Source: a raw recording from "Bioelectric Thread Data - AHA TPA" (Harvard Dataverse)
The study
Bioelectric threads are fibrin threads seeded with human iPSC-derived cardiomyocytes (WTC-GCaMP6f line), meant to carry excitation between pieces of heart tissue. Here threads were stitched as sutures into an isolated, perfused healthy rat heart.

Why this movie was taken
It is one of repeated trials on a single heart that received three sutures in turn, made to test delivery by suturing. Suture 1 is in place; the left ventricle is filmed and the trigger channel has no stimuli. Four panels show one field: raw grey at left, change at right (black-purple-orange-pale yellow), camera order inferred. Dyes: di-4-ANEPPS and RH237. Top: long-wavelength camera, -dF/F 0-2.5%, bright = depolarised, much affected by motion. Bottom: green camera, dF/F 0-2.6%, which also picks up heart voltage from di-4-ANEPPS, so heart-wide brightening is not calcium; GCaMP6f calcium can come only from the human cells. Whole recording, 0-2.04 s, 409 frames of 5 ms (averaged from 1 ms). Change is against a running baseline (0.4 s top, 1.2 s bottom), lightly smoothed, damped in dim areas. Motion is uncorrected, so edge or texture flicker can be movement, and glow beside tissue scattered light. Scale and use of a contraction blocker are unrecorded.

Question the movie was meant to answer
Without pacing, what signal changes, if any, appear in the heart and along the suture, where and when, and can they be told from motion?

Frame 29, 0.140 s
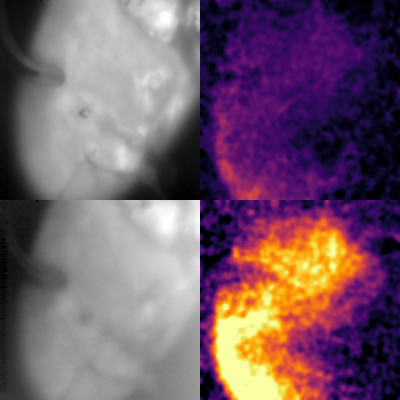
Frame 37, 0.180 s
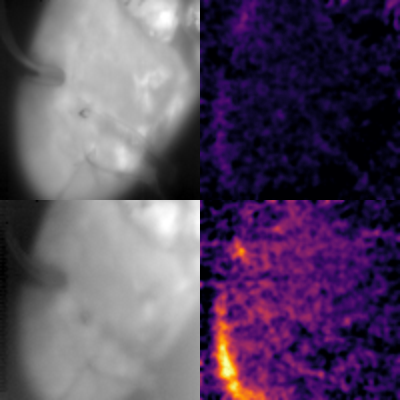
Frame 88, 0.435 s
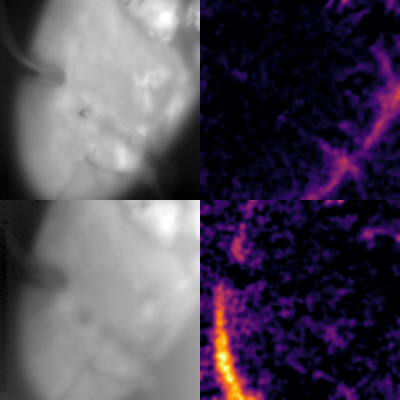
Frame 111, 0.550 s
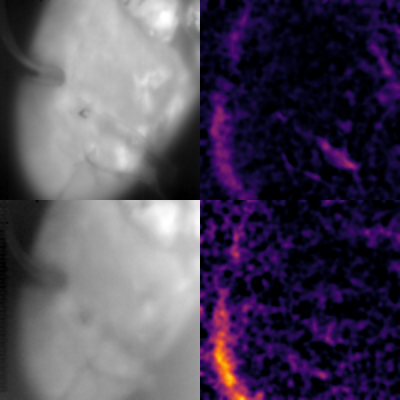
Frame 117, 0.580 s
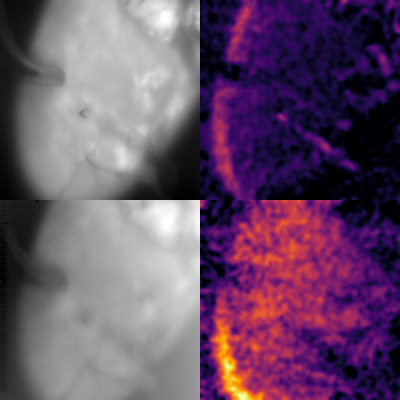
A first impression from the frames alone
A late and weak wedge of ventricular activation starts at the presumed stitch pit and follows the suture groove. At 0.140 s both cameras show a notch in the depolarised area, with its tip close to the pit. The wall on either side of the groove has fired while the muscle between pit and junction lags. The same wedge stays weak at 0.580, 1.395-1.400 and 1.805-1.820 s. The notes put the lag at about 2 ms and blame fat or connective tissue, but do not remark that the wedge lines up with the stitch. Inference: the needle and thread may have injured, compressed or locally underperfused the muscle, so that it conducts late or depolarises less. If so, delivery by suture would leave an electrical footprint in the host even when the graft is silent. Pale covering tissue, wall curvature, scattered light or uneven dye could give the same wedge, and low amplitude can make onset look late.

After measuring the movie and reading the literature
Dim wedge beside suture probably predates the stitch
In one rat heart, muscle beside a stitched-in cell thread gave a weak electrical signal in all 15 beats measured, but the line of the stitch did not fire later than the muscle on either side, and a similar weak patch was there in 10 of 10 beats of a recording that appears to predate the stitch.

A first reader saw a wedge of left ventricle beside a suture stay dark as the heart fired, and proposed that the stitch had left an electrical footprint.

The evidence that would settle this is missing: there is no matched spontaneous recording before and after stitching, no histology, and the pre-suture movie is paced. Cause is therefore untested, and everything comes from one heart.

The weakness is real. The groove strip gave under 0.6 of the far-muscle signal in 5 of 5 beats, and in 10 of 10 beats of the replicate. Absolute change falls too, and both cameras show it.

The lateness is partly real, which goes against my first reading. The right part of the wedge fired after far muscle in 15 of 15 beats, by about 1.5 ms, and in the cited frame it had barely risen. But it was scarcely later than a band well clear of the groove (mean excess 0.06 to 0.40 ms), which fits a wave reaching the right border last. The stitch line itself was later than the muscle on its two sides in only 3 of 15 beats, and the pit kept 0.86 of normal amplitude. A simulation shows that 5 ms averaging would not hide or create a lag of 1 ms. Light scattered from neighbours could still mask one.

A similar patch seems to predate the stitch. In 005, logged as before suturing and without a detectable pit, a lower streak was weak in 10 of 10 beats. Aligned on resting anatomy, its fine amplitude pattern resembles that after suture (r=0.71, above 2,000 random alignments). A stricter test was less clear: three alignments beat chance at 1-2%, two others reached only 10% and 14%, and two more failed outright. I put the pre-existing patch at about 70%.

Stitching may have changed something. The lower right fell from 0.52-0.63 of muscle signal to 0.18 in all five alignments. The right band, away from the groove, dimmed as well, which suits new cover, dye loss or tilt better than injury along a track, but injury is not excluded.

The nearest work I opened, PMC7523067, describes smaller, equally timed host signals attributed to muscle beneath grafts; PMC6199960 describes weak signals over scar in rat. The record does not mention the wedge, and no source paper was found. What remains is a weak patch next to a suture, probably older than the suture, and not a demonstrated footprint.

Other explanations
1. Suture injury or ischaemia made the whole wedge: about 7%. For: it lies beside the pit-junction line; signal at lower right fell after stitching. Against: weak streak in 005 in 10/10 beats; pit near normal in 15/15; groove not later than flanks in 12/15.
2. Injury or compression enlarged an older patch: about 20%. For: lower right weaker in 5/5 alignments. Against: the right band, well clear of the groove, dimmed too, which suits cover, dye or tilt. Not separable here.
3. New cover (thread, shed cells, blood) or changed tilt enlarged it: about 55% for the enlargement; untested.
4. A delay specific to the wedge. For: later than far muscle in 15/15 beats, and than the right band in 10/15. Against: mean excess over that band only 0.06-0.40 ms. About 20%.
5. Motion: about 5%. The weak wedge is in both cameras and time-locked to the upstroke.
6. Bright background dilutes dF/F: partial at most, as absolute change falls too.
7. Different wall in 005, or 005 not pre-suture: about 20%; order comes from the log and alignment is approximate.

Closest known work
Nearest opened: PMC7523067 (passages), guinea pig hearts with human GCaMP3 grafts. Same: equally timed but smaller host signals, attributed to muscle deep to an overlying layer; 2.4% against 4.7% in injured host tissue. Differs: chronic injury, engrafted cells, no suture. 
PMC6199960 (passages): low-amplitude widefield signals in rat infarct; superficial connective tissue without action potentials over muscle that fires. Differs: five-week scar.
PMC5003011 (passages): cell-seeded fibrin sutures in rat hearts, mechanical endpoints; the terms conduction and electrical gave no relevant passage.
Not opened, abstract openings only: PMC4400155, PMC4164003, PMC6798176 (scattering and optical upstrokes), PMC6004416 (fibrin microthreads with human cardiomyocytes).
Left as new: only that such a weak patch lies beside a fibrin suture in one heart, a location, not a mechanism.

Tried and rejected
My earlier use of beat 1 (one mid-groove box at 0.90 of peak at frame 29, ahead of muscle) is withdrawn: that box was behind muscle in the other 4 of 5 beats. The larger groove strip was level with or behind muscle in that frame. My statement that the notch is only a display effect is withdrawn for the right part of the wedge.
Could processing have made it? The colour panel clips at 2.6% and a fixed scale makes weak signals look late, so it was not used for timing. A simple simulation of 5 ms averaging at 0.43 amplitude with measured noise recovered delays of 0, 1, 2 and 3 ms as 0.01, 1.04, 2.02 and 3.00 (sd 0.22-0.35), so averaging neither creates nor hides a 1 ms lag; it did not model scatter, 8-bit rounding or motion. Any display black level could bias percent values, though not the lag.
Alignment failures: loose-mask green collapsed to an edge; whole-field top camera gave wedge-half r=-0.17.

